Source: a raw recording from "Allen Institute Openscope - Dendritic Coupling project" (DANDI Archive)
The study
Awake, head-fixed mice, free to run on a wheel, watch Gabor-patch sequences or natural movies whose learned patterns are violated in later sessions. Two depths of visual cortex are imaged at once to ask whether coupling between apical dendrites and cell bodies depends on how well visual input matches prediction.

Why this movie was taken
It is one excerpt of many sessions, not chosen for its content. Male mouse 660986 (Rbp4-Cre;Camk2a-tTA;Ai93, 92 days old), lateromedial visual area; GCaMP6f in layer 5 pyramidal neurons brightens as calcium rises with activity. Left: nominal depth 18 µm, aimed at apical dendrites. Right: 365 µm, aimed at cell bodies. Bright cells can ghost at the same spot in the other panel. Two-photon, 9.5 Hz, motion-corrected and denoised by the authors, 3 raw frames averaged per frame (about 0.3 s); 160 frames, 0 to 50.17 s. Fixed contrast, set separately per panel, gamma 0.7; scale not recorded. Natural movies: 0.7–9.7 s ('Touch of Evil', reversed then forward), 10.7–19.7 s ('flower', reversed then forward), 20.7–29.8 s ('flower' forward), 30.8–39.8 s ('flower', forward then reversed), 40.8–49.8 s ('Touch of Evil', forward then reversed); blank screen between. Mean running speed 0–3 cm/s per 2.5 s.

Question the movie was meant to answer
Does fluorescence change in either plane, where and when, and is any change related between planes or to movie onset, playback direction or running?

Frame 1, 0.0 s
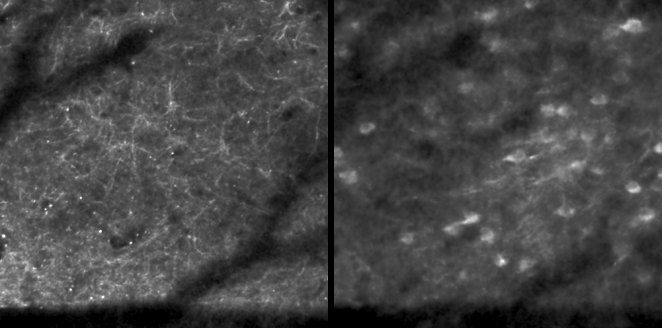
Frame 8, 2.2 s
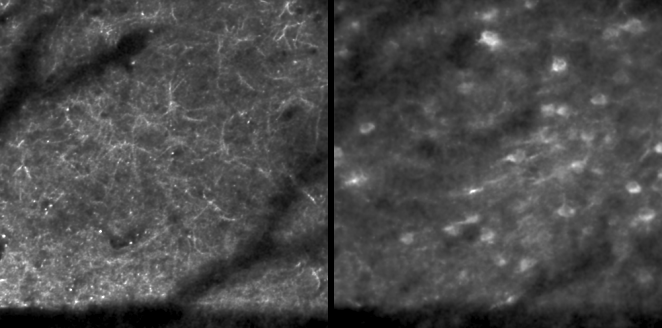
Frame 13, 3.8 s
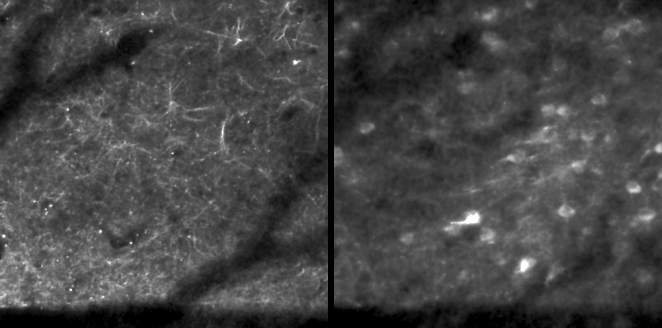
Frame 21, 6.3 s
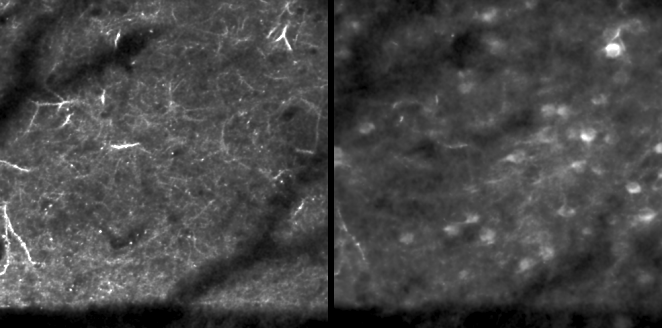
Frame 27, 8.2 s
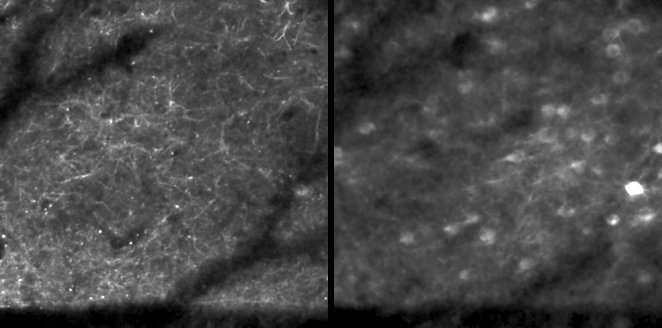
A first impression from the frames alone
Near-silence recurs about 4.5–5 s after movie onset, followed by renewed activity. Seen, with the notes: both planes are quiet near 25.9, 36.0 and 45.4 s, roughly 5.2, 5.2 and 4.6 s after their onsets. Layer 1 branches also fade by 15.1 s, and activity is low near 4.7–5 s apart from the upper-right fork. Renewed events follow (6.3, 15.5–16.4, 26.2–29, 37.2–37.9, weakly 46.4 s). The quiet occurs in both titles, and in the clip with no presumed direction change. Inference: onset activity adapts over 4–5 s and a mid-movie transition or clip restart re-engages the network; a slow intrinsic cycle entrained by the 10 s schedule is another option. The notes treated silences and switches separately and did not report this shared phase.

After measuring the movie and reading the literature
Mid-clip lulls in five clips, unproven elsewhere
In one mouse's recording, visible activity fell nearly silent 3.4 to 5.5 seconds into three of five 9-second movie clips, but two of three other movie recordings showed no clear average dip, so whether the movie sets this timing is unresolved.

The decisive test, an onset-aligned average over the whole session with actual direction-switch times, could not be run. The average-dip test came out against a general effect in 2 of 3 other natural-movie recordings.

Seen: layer 5 neurons in this mouse are active in shared bursts separated by lulls. Strict silence in both planes falls at 24.6-25.2, 35.3-36.3 and 44.2-46.1 s, in 3 of 5 clips; 2 of 4 between-clip blanks are as silent. By active area all 5 clips dip near 4.7 s (mean -0.53 log10), but by event count clips 1 and 2 do not. Renewal follows and is weakest in the last clip.

Locked to onset? With onsets randomised independently, p=0.002, or 0.018 after searching dip position. With the schedule slid rigidly, keeping burst spacing, p=0.05, or 0.28. The window, fixed from this movie, finds a small average dip in rec_15984310 (-0.24, p=0.015) and none in rec_15983930 or in the same mouse a day earlier, which ran through much of that excerpt.

Against my preferred reading: 10 of 12 individual clips in those three movies do dip (p=0.025 independent, 0.051 rigid), and 15 of 17 over all four, though that total includes the movie that suggested the test. The pooled size in the three others is not significant (p=0.125-0.18). A dip as large as the main one would probably have been detected in each (power 76-80% or more for 0.6 log10); a 0.3 log10 dip often would not. A smaller, common lull therefore stays open.

Untested or weak: cause. A direction switch is not required, because the lull and renewal occur in flower forward. Matching flower-forward halves show no frame-by-frame match. Running correlates with activity, but removing running and trend leaves the dip at -0.54, so running does not account for it at this 2.5 s resolution.

Could processing do it? Three-frame averaging does not make the dip; further averaging leaves it unchanged. Motion and focus are steady. The authors' denoising may hide small events, so 'silence' means no visible event. Crosstalk between panels means the two planes are not fully independent. The excerpt, 480 of 37,415 raw frames, could well have produced the apparent regularity by selection of five clips.

My conclusion, about 52% likely, is chance alignment of irregular bursts; an onset-related waning is the main rival at 20%. The nearest opened paper, PMC10619982, already reports population activity that varies across movie frames in other visual areas. A fixed-time lull would be the only new part, and it is not established.

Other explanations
1) Onset-driven activity that wanes over 4-5 s, without a mid-clip trigger: about 20%. FOR: the average rises at 1-2 s and troughs at 4.5 s; 4 of 4 clips dip in rec_15984310. AGAINST: absent on average in two movies; cannot itself explain renewal.
2) Mid-clip transition re-engaging the network: about 6%. AGAINST: the lull and renewal occur in flower forward, with no switch, and three of the four dipping clips in rec_15984310 are single-direction. Untested: actual switch times are not in the record.
3) Movie content: about 9%. FOR: soma-plane pattern correlation of the two flower-forward first halves 0.26 against mean -0.04, SD 0.16. AGAINST: their frame-by-frame correlation is 0.03/0.005, below the 95% null of 0.24-0.25; the lull spans titles. With one pair this is weak evidence either way.
4) Running/arousal: about 6%. FOR: activity follows speed in the main movie (rho 0.52, above all 19 circular shifts). AGAINST: rho falls to 0.36 after detrending (2 of 19 shifts as high), and removing trend and running leaves the dip unchanged (-0.54, p_ind 0.0035). Speed bins are 2.5 s; pupil and eye data were not available.
5) Intrinsic 5 s cycle entrained by the schedule: about 5%. FOR: layer 1 autocorrelation 0.23 at 5 s. AGAINST: soma plane 0.05.
6) Motion, focus, bleaching or processing: about 2%; see a check.

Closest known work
Nearest opened: PMC10619982 (passages). Same: population-averaged activity in V1 and AM-PM rises and falls at specific movie frames. Differs: other areas, many repeats of a continuous movie, not L5 calcium in LM. Left as new: only a lull at a fixed time after onset regardless of title or direction, which is not established here.
PMC8397750 (opened, passages): V1 L2/3 neurons answer repeated clips in sparse, time-precise episodes; no mid-clip silence in passages read.
PMC6974354 (opened, passages): L5 tuft and soma events are tightly coupled in darkness and with gratings; explains shared lulls.
PMC8967903 (opened, passages): running modulates many neurons in all visual regions and layers.
PMC10860604 (opened, passages): pattern violation in somata and dendrites with other stimuli.
PMC5298877 (not opened, abstract): contrast adaptation in mouse V1 depends on behavioural relevance.

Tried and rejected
Motion or focus (no). Running as the cause of the dip (dip unchanged after removing it; I had first given running more weight). Dip produced by one clip (no). Extra 3-frame averaging (dip unchanged). Content match (no sequence match). A 5 s rhythm (layer 1 only, weak). Threshold dependence (clips 3-5 survive, 1-2 do not). Free-phase comparison (descriptive): at the best free phase the main movie reaches -0.54, rec_15985156 -0.40 and the Gabor movies -0.23/-0.24, so the main dip is deeper than those, which goes against pure chance alignment.

